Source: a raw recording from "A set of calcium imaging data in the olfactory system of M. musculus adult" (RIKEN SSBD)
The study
In vivo two-photon GCaMP imaging of sensory neurons, their axon terminals in glomeruli, and mitral/tufted cells, comparing activity during nasal airflow and during odors at several dilutions. This is one recording of many; a continuous-airflow recording at the same dilution is also in the record. It was not chosen for what it shows and may be uneventful.

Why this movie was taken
It films mitral/tufted cells (dendrites in glomeruli, inferred) in a living mouse with amyl acetate 1:100000 and periodic airflow, one artificial sniff per 0.6 s (odor, dilution and airflow inferred). GCaMP variant is not recorded. Both panels show the same 509 x 24 µm strip, 0.66 µm per pixel. Top: fluorescence in gray. Bottom: dF/F against the mean of 41-46 s: black no change, red +30%, yellow +80%, white +150% or more, blue -25%, cyan -50%. 188 frames, 0.106 s apart, each the mean of 3 scans, cover 41.0 to 60.8 s of a 315 s recording. Stimulus times are not recorded; the first of six odor presentations is inferred at about 48 s. The dF/F is blurred by 4 µm, detector offset is not subtracted, and motion and bleaching are not corrected.

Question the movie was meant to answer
Does fluorescence change along the strip with the sniff cycle or around the inferred odor onset, and if so where and when?

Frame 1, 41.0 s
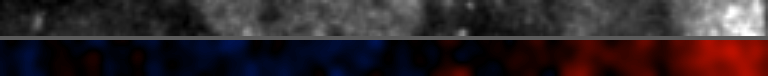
Mitral and tufted cells, the output neurons of the olfactory bulb, each send an apical dendrite into a glomerulus, where its tuft receives glutamate from sensory axons that share one odorant receptor. GCaMP in these tufts probably reports calcium entering with synaptic drive and back-propagating spikes. Periglomerular and short-axon cells shape that drive by inhibition, so an output tuft can be excited or suppressed. In other work, airflow alone can drive sensory neurons, partly because they are mechanosensitive, and mitral/tufted activity often follows the sniff [PMC7378796]. The experiment asks how a very dilute odor adds to this rhythm, with artificial sniffs inferred every 0.6 s.

The strip crosses several glomeruli: a broad patch of neuropil about 150 µm wide, possibly more than one glomerulus, dimmer tissue on either side, and a very bright glomerulus cut off at one end. About 7 s before the inferred odor onset, the tufts are not all at the same level. Calcium in the bright end glomerulus is roughly 20% above its 41-46 s mean, with a weaker rise in the tissue beside it, while the broad patch sits slightly below its mean. This could be a phase of the sniff response or a spontaneous burst; one frame cannot separate these from slow drift or tissue movement.

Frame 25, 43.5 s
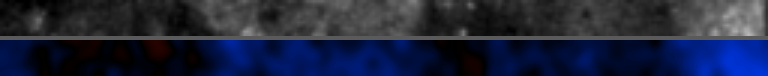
The output tufts are rising and falling together before any inferred odor, so airflow alone probably drives them. Calcium in the bright end glomerulus peaks near +15 to +25% at 41.5, 42.1, 42.7 and 43.3 s and falls to about -20% between peaks, close to one cycle per 0.6 s as expected for one input per artificial sniff. These regular reversals rule out slow drift as the explanation for the earlier rise. In the continuous-airflow recording of the same field this cycle is absent, which supports airflow pulses as its source.

The broad patch swings less, by 5-10% either way, and runs ahead by about one sample: it is already up at 43.1 s while the end glomerulus sits at its mean, and back near its mean by 42.8 s while that one is still high. Different glomeruli may therefore have different sniff phases, set by receptor input and local inhibition. The dim tissue between patch and end, and the far edge beyond the patch, cycle more weakly; a stretch just beside the patch stays nearly flat. Landmarks barely shift sideways, but movement in depth could contribute.

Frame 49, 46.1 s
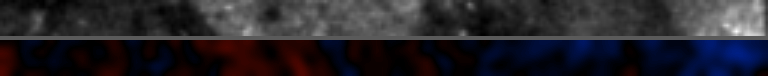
The output tufts keep cycling on airflow alone, with no sign yet of an added odor response. In the bright end glomerulus, calcium peaks at about +15 to +25% at 43.9, 44.5, 45.0 and 45.7 s and falls to about -20% between peaks. One rise per 0.6 s strengthens sniff-locked drive.

The broad patch's lead repeats: at 44.0 s it has returned to its mean while the end glomerulus is still raised, and at 46.1 s part of it is already up while the end remains low. The lead is probably a little under 0.1 s, and could come from earlier receptor input or faster local inhibition. Such offsets are hard to explain by one uniform tissue movement.

The dim neuropil between patch and end glomerulus cycles weakly and roughly with the end. Part of it, about 45 µm wide and separated from the patch by a dim gap, rises to +15% at 45.0 s, about twice its usual sniff peak, before falling again. That could be a spontaneous burst or ordinary variation in this tissue, since no odor is expected yet.

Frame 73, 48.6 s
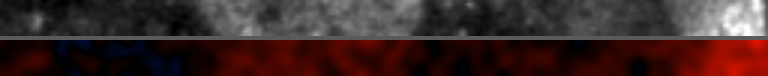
The output tufts are still following the airflow rhythm, and no odor response stands out yet. In the bright end glomerulus, calcium falls to about -20% at 46.6 s, reaches only +14% at 46.8 s, +7% at 47.5 s and +11% at 48.1 s, then about +20% at 48.6 s, with troughs of -20 to -25% throughout. That last rise follows the inferred onset, but it falls at the expected peak of the 0.6 s cycle and matches peaks before 46 s. The weak peaks and the deepest trough, at 47.8 s, came before 48 s, so they are probably cycle-to-cycle variation in drive or inhibition. Very dilute odor may need several sniffs to show.

The broad patch keeps its lead, raised at 47.4 s and slightly low at 48.2 s, both with the end near its mean. The far edge beyond the patch cycles with it, which leaves only the tissue between them nearly flat.

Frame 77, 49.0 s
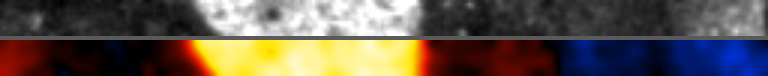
The mitral/tufted tufts of the broad patch have just been strongly excited, probably by odor-driven glutamate release from their sensory axons. Their calcium dips about 5% below its mean at 48.8 s, passes +18% at 48.9 s and exceeds +100% at 49.0 s, far beyond the earlier swings of up to 10%. The surge starts from the trough, when the next airflow-driven rise was due, so the odor input may have arrived with a sniff, about 1 s after the inferred onset. In the continuous-airflow recording of this field the patch surges at almost the same time, about 0.1 s earlier, and less strongly (+60 to +75%), so odor delivery is the likely cause and a sniff pulse is not required.

Landmarks hold still, and the surge stops sharply at the patch borders. That could be one glomerulus whose receptor detects very dilute amyl acetate, but the median mouse glomerulus is only about 78 µm across [PMC12686850], so two responding together are quite possible. The far edge also rises, to about +15%.

The end glomerulus keeps cycling, falling from about +20% to -15%; lateral inhibition is not needed to explain that. The patch was already back at its mean at 48.7 s while the end was still peaking, consistent with its lead.

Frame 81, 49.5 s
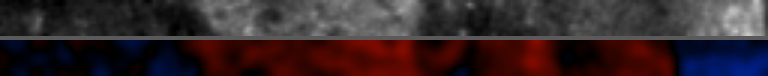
The odor-driven burst in the broad patch lasts about one sniff. Calcium in its mitral/tufted tufts holds near +100-115% at 49.2 s, falls to about +55-75% at 49.3 s and +30-35% at 49.4 s, and is near +10% by 49.5 s. So drive probably stopped soon after the peak, as odor input waned and local inhibition cut in, since GCaMP can only slow the visible fall. The part nearest the end glomerulus falls later, which keeps two responding glomeruli or subregions possible.

A second unit, about 45 µm wide, joins roughly 0.1 s later, jumping to +45-50% by 49.2 s and then fading more slowly at first. A dim gap separates it from the patch, so it is probably another glomerulus with weaker or later receptor input. The far edge also rises further, to about +20%.

The end glomerulus only repeats its usual cycle, reaching about +20% at 49.3 s and falling to about -10% by 49.5 s, so its receptor probably adds no odor drive here.

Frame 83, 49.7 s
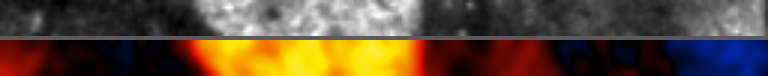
The broad patch's mitral/tufted tufts fire a second strong burst, about 0.6 s after the first. Their calcium never fully resets: it bottoms near +10%, starts up to about +17% at 49.6 s, then leaps to +70-80% by 49.7 s. The spacing equals one sniff, so each sniff may be delivering its own packet of odor. But in the continuous-airflow recording of this field the patch also has a second, weaker peak at 49.7 s, so part of the timing could come from how the odor was delivered or from the circuit itself. A single slow odor wave would not give this fall and steep return, and the repeat makes a chance spontaneous burst at 49.0 s less likely. Both ends of the patch rise together, which neither proves nor excludes two glomeruli.

The neighbouring 45 µm unit again trails, dropping close to its mean at 49.6 s and only reaching about +15% at 49.7 s, consistent with its earlier delay. The far edge also rises, to about +15%.

The end glomerulus sinks to about -20% before recovering to about -10%. That trough is no deeper than those before odor, so it gives no sign of lateral inhibition.

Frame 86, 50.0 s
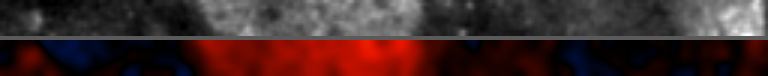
The broad patch's second burst also ends within about 0.4 s of its peak, as expected if its mitral/tufted tufts get a short packet of odor-driven glutamate. Their calcium holds near +70-80% at 49.8 s, then falls to about +50% and +20% by 50.0 s. This peak is below the first, which exceeded +100%. Sensory adaptation, GABA-mediated presynaptic inhibition of the receptor axons or a smaller odor dose could explain that; two bursts cannot show a trend, although the second peak is also the smaller under continuous airflow.

The part nearest the end glomerulus again falls last, still near +25% at 50.0 s. That repeat makes a real subdivision more likely, either two glomeruli or tufts with different timing.

The 45 µm unit again peaks after the patch's jump, but only reaches about +22% at 49.8 s, roughly half its first response.

The end glomerulus recovers only to about +10%, below its more usual +15-20%. Peaks as weak as +7 and +11% occurred at 47.5 and 48.1 s without any patch burst, so ordinary variation explains this without lateral inhibition.

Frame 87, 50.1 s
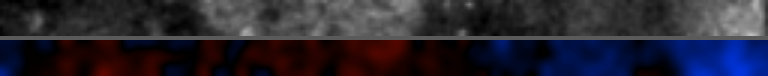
The output tufts are between sniffs, so calcium is being cleared faster than it enters. The broad patch's mitral/tufted tufts fall from about +20% to about +5%, and parts are back at their mean. That is slightly lower than the roughly +10% left after the first burst, as expected after a smaller second one, though still above the -5 to -10% troughs before odor. The side nearest the end glomerulus is again the last to empty, another sign of slower tufts or a separate subdivision there.

The end glomerulus drops from near its mean to about -15% in 0.1 s, where its usual cycle should be falling. The 45 µm unit and neighbouring tissue dip with it, by about 5%, while tissue beyond the patch stays a few percent raised. That contrast argues against uniform dimming, but tilt or depth movement could contribute. Lateral inhibition is not needed, because similar falls preceded odor. If odor persists, the patch should burst again near 50.3 s.

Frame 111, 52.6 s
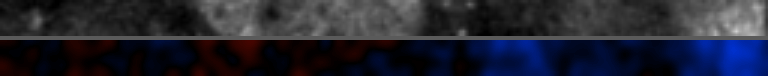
The broad patch's mitral/tufted tufts give one last, weak response and then return to their airflow rhythm, so odor drive has probably waned. At 50.3-50.4 s, when a third burst was due, their calcium reaches only about +10-16%, most on the side nearest the end glomerulus, compared with peaks of 5-11% before odor. Later peaks are 4-7%, with troughs near -5%. Clearing odor, receptor adaptation or growing inhibition could each explain this.

The end glomerulus swings from about +25% at 50.5 s to -25% at 51.4 s, then about +18% and -24%, still on the 0.6 s cycle and within its range before odor.

The small unit that responded to odor now stays below its mean at nearly every sniff phase. From about 50.7 s its sniff peaks reach only -2 to -6%, where they used to reach about +7%, and its troughs deepen to about -10%, while its neighbours on both sides cycle as before. Its tufts may be receiving less excitatory drive per sniff, or lasting inhibition, after the odor. A local focus shift remains possible, though it would have to spare the tissue beside it.

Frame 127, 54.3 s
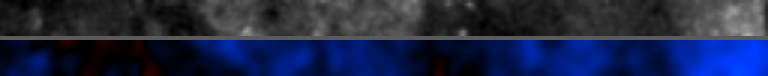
The output tufts are back to following airflow, with no new odor burst visible. In the end glomerulus, calcium alternates between raised levels at 52.9, 53.5 and 54.0 s (about +5 to +20%) and troughs near -20% at 53.2, 53.8 and 54.3 s. Reversals this regular fit one airflow-driven input per 0.6 s sniff.

The broad patch swings by less than 10%, and reaches about +5-10% at 53.9 s, when the end is still just below its mean, as its usual lead predicts. Its trough of about -10% at 54.3 s matches those before odor, so its airflow drive shows no lasting inhibition.

The small odor-responding unit is still depressed. Its sniff peaks are close to or just below its mean and its troughs about -10%, a partial recovery at most. Tissue on the patch's other side is a few percent raised at 53.2 s, when the patch is low, which argues against uniform dimming.

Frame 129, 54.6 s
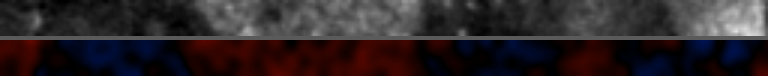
The output tufts are on the rising phase of one airflow-driven cycle, and three consecutive samples show its order. The broad patch climbs from about -10% at 54.3 s to near its mean at 54.4 s, when the end glomerulus is still near -17%. By 54.6 s the patch is about +7% and the end is only just reaching its mean. The far edge beyond the patch rises with the patch, passing its mean at 54.4 s. Receptor inputs of different latency, or different local inhibition, could produce this sequence.

Within the patch, the side nearest the end glomerulus is slightly behind at 54.4 s, in the same direction as after the odor bursts, so the slower subdivision may also appear on airflow alone. The patch's quick recovery argues against lasting inhibition there.

The small odor-responding unit rises only to just below its mean, while the stretch beyond it, nearer the end, climbs slightly above. The odor-responding tufts are therefore still held down when their neighbour is not. Tissue on the patch's other side is a percent or two low, opposite to its neighbours.

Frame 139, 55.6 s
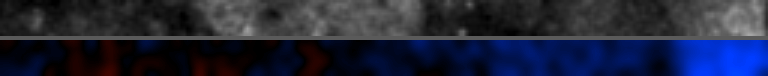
The mitral/tufted tufts complete another airflow-driven cycle, with no odor burst. Both main glomeruli are low at 54.9 s. The broad patch has recovered to about +6% by 55.1 s, when the end glomerulus is still near -12%; the end then climbs to about +18% by 55.3 s and drops to roughly -23% by 55.6 s. Its successive falls begin about 0.6 s apart, supporting one input per sniff. At 55.3-55.4 s the patch side nearest the end stays higher longer, as expected of its slower subdivision.

Tissue on the patch's other side is raised by 2-3% at 54.9 and 55.4 s, while the patch is low or falling. It may prefer a later sniff phase, but the change is very small. In other work, tufted cells share a common sniff phase while mitral cells are more widely spread [PMC7378796]; depth movement remains possible.

The small odor-responding unit still cycles below its mean, from about -10% to zero, and is about -4% at 55.3 s between raised neighbours, so its depression persists.

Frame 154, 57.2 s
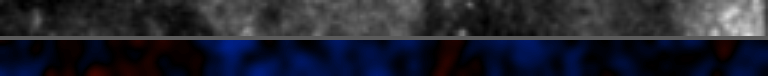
The mitral/tufted tufts keep following airflow, about one calcium cycle per 0.6 s sniff, and no odor burst appears. The end glomerulus rises to about +10% at 55.8 s, is near -22% at 56.1 s, reaches roughly +10% at 56.5 s and falls to -22% again at 56.8 s. Its troughs are as deep as ever, while these peaks are on the weak side.

The broad patch swings by 5-9% either way. It is raised at 56.9 s and low by 57.2 s, with the end near its mean both times, as its lead predicts. The far edge rises and falls with the patch, whereas tissue between them is clearest, about +5%, at 56.7 s when both are low. That supports its later sniff phase, though depth movement remains possible.

The small odor-responding unit reaches its mean at 55.8 s and +5% at 57.0 s, but its troughs still reach -8 to -10% and its cycle average stays about 4% low. Its depression after odor has partly eased and not ended.

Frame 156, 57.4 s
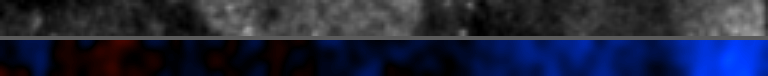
The mitral/tufted tufts pass through the low point between sniffs, and each glomerulus reaches it in turn. The broad patch goes from about -6% at 57.2 s, when the end glomerulus is still near its mean, to -9% at 57.3 s. The end drops to about -18% within that 0.1 s and to -23% by 57.4 s, while the patch climbs back close to its mean. Excitatory drive to the end tufts has probably lapsed, letting calcium clear; a fall this fast needs no added inhibition. The neuropil between patch and end, including the small odor-responding unit, dips to about -10%, roughly with the end.

The patch recovers first on the side away from the end, again matching its slower subdivision nearest the end.

Tissue on the patch's other side is only about 2% raised, 5% in places, roughly 0.6-0.7 s after its 56.7 s high. That fits a later sniff phase and argues against uniform dimming, though local depth movement remains possible. No odor burst appears.

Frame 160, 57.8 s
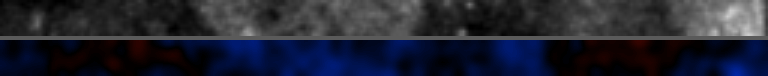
The mitral/tufted tufts run through nearly a whole airflow-driven cycle, and consecutive samples catch both main glomeruli rising and falling. The broad patch peaks first, about +7% at 57.5 s, and is back near its mean by 57.7 s. The end glomerulus leaps from about -23% to +8% at 57.5 s, peaks near +21% at 57.6 s and is slightly low by 57.8 s. This shows the patch's roughly 0.1 s lead directly. Its lows at 57.3 and 57.8 s fit one input per 0.6 s sniff, with no odor burst.

Dimmer neuropil beside the end rises with it, to about +10%, but is still slightly raised at 57.8 s. A sharp border separates it from the small odor-responding unit, which only reaches its mean and falls to -8%. So the two are probably different glomeruli, and the one that responded to odor is still the depressed one.

Tissue on the patch's other side barely changes. The end's falls are fast for GCaMP, so airflow-linked movement may contribute.

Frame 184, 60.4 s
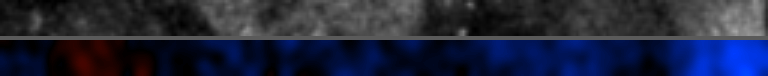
The mitral/tufted tufts still follow airflow, and nothing like the odor bursts returns. Calcium in the end glomerulus is about +16% at 58.3 s, +18% at 58.9 s and +11% at 60.1 s, with troughs of about -20% between, including 59.1 and 60.4 s. At 58.7 s the broad patch and far edge are raised by about 3-7% while the end is at its mean, so the patch's lead persists.

Tissue on the patch's other side is 2-3% raised at several end troughs, including 59.1 and 60.4 s, when the patch is slightly low. The repeat strengthens its later sniff phase, perhaps through delayed input or inhibition, though the change is small and airflow-linked depth movement could repeat too.

The stretch next to the end, beyond the small odor-responding unit, reaches about +9% at 58.3 s, when that unit is only at its mean. The unit still averages about 4% low, so its depression has outlasted the odor bursts by some 10 s.

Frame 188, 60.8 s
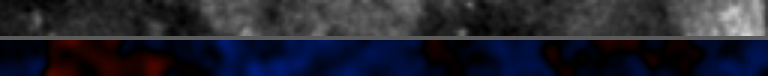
The mitral/tufted tufts close the clip with another airflow-driven cycle, and the odor bursts do not return. From shared lows at 60.4 s, the broad patch and far edge rise to about +4-6% by 60.5 s, while the end glomerulus has only climbed from about -20% back to its mean. The end reaches about +12% at 60.6 s and holds it at 60.7 s, when the patch is already near its mean. The patch therefore leads by about 0.1 s on both rise and fall, probably through earlier receptor input or faster inhibition. Neuropil beside the end rises with it to about +7%, while the small odor-responding unit only reaches its mean.

Tissue on the patch's other side is near its mean through this peak but about 2% raised at 60.4 and 60.8 s, when the patch is low. It looks nearly antiphase, though very weakly, from delayed input, inhibition or depth movement.

Across the clip, airflow drives a modest, staggered rhythm along much of the strip. Only the bursts at 49-50 s, strongest in the patch, clearly exceed it, so the excitation by odor was local and brief; the small unit's weaker sniff responses were its longest trace.

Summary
Mitral/tufted cell tufts receive glutamate from sensory axons in each glomerulus, while local interneurons shape that drive. From 41 to 48.7 s, GCaMP signal rose and fell once per 0.6 s, fitting one airflow-driven input per sniff. The end glomerulus swung by about 20-25% either way, and the broad patch by up to 10%, a little under 0.1 s earlier.

At 48.9-49.0 s the patch's tufts surged past +100%, then fell to about +10% by 49.5 s. A second burst reached +70-80% at 49.7 s and had nearly cleared by 50.1 s; a third reached only about +10-16% at 50.3-50.4 s. A neighbouring 45 µm unit joined about 0.1 s later and more weakly, while the end glomerulus kept cycling. Odor input to sensitive receptors probably drove these bursts, perhaps sniff by sniff; adaptation, inhibition or less odor could have ended them. The patch then returned to its airflow rhythm, but the small unit stayed low: its sniff peaks fell from about +7% to about zero through 60.8 s.

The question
Yes for the changes, partly for their cause. Fluorescence cycles along much of the strip at 0.6 s, most strongly in the end glomerulus; the consecutive frames at 54.3-54.6 and 57.2-57.8 s show the order best. Sniff times are not recorded, but in the continuous-airflow recording of the same field this cycle is absent, which ties it to pulsed airflow. Airflow-linked movement in depth may still add to it.

A much larger change begins about 1 s after the inferred onset: the patch at 49.0 and 49.7 s, with a smaller unit beside it at 49.2 and 49.8 s. Under continuous airflow the patch also responds at 48.9 s and again, weakly, at 49.7 s. That supports odor as the cause and means the repeat need not come from sniffing. The onset is itself inferred and only one presentation is shown in each recording, so odor is probable, not proven. The end glomerulus shows no clear odor response.

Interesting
1. Neighbouring regions keep different sniff phases: the patch leads the end by 0.06-0.1 s, and its side nearest the end trails the rest by about 0.02 s and falls last after the odor bursts. At about 150 µm the patch may be two glomeruli. Tissue on its other side looks antiphase, but by only 1-2%. Receptor latency or inhibition could set these. I am sure of the lead, less of its cause. Record airflow, image sensory terminals, label single receptor types and add a calcium-independent marker to expose movement.

2. The odor bursts shrink from over 100% to about 80% and then about 15% in three sniffs. This could be receptor adaptation, presynaptic inhibition or a brief odor pulse. A second, smaller peak under continuous airflow favours something in odor delivery or the circuit over sniffing alone. The decline is clear but comes from one trial. Compare the later presentations with photoionization readings of odor, and block GABA-B receptors locally.

3. The small unit that responded to odor stays below its earlier level for at least 10 s, losing mainly its sniff-driven peaks, while its neighbours recover at once. This could be lasting inhibition, adapted receptor input or a local focus change. I am sure of the drop, unsure of its cause. Check whether it recovers before the next presentation and deepens with each one.

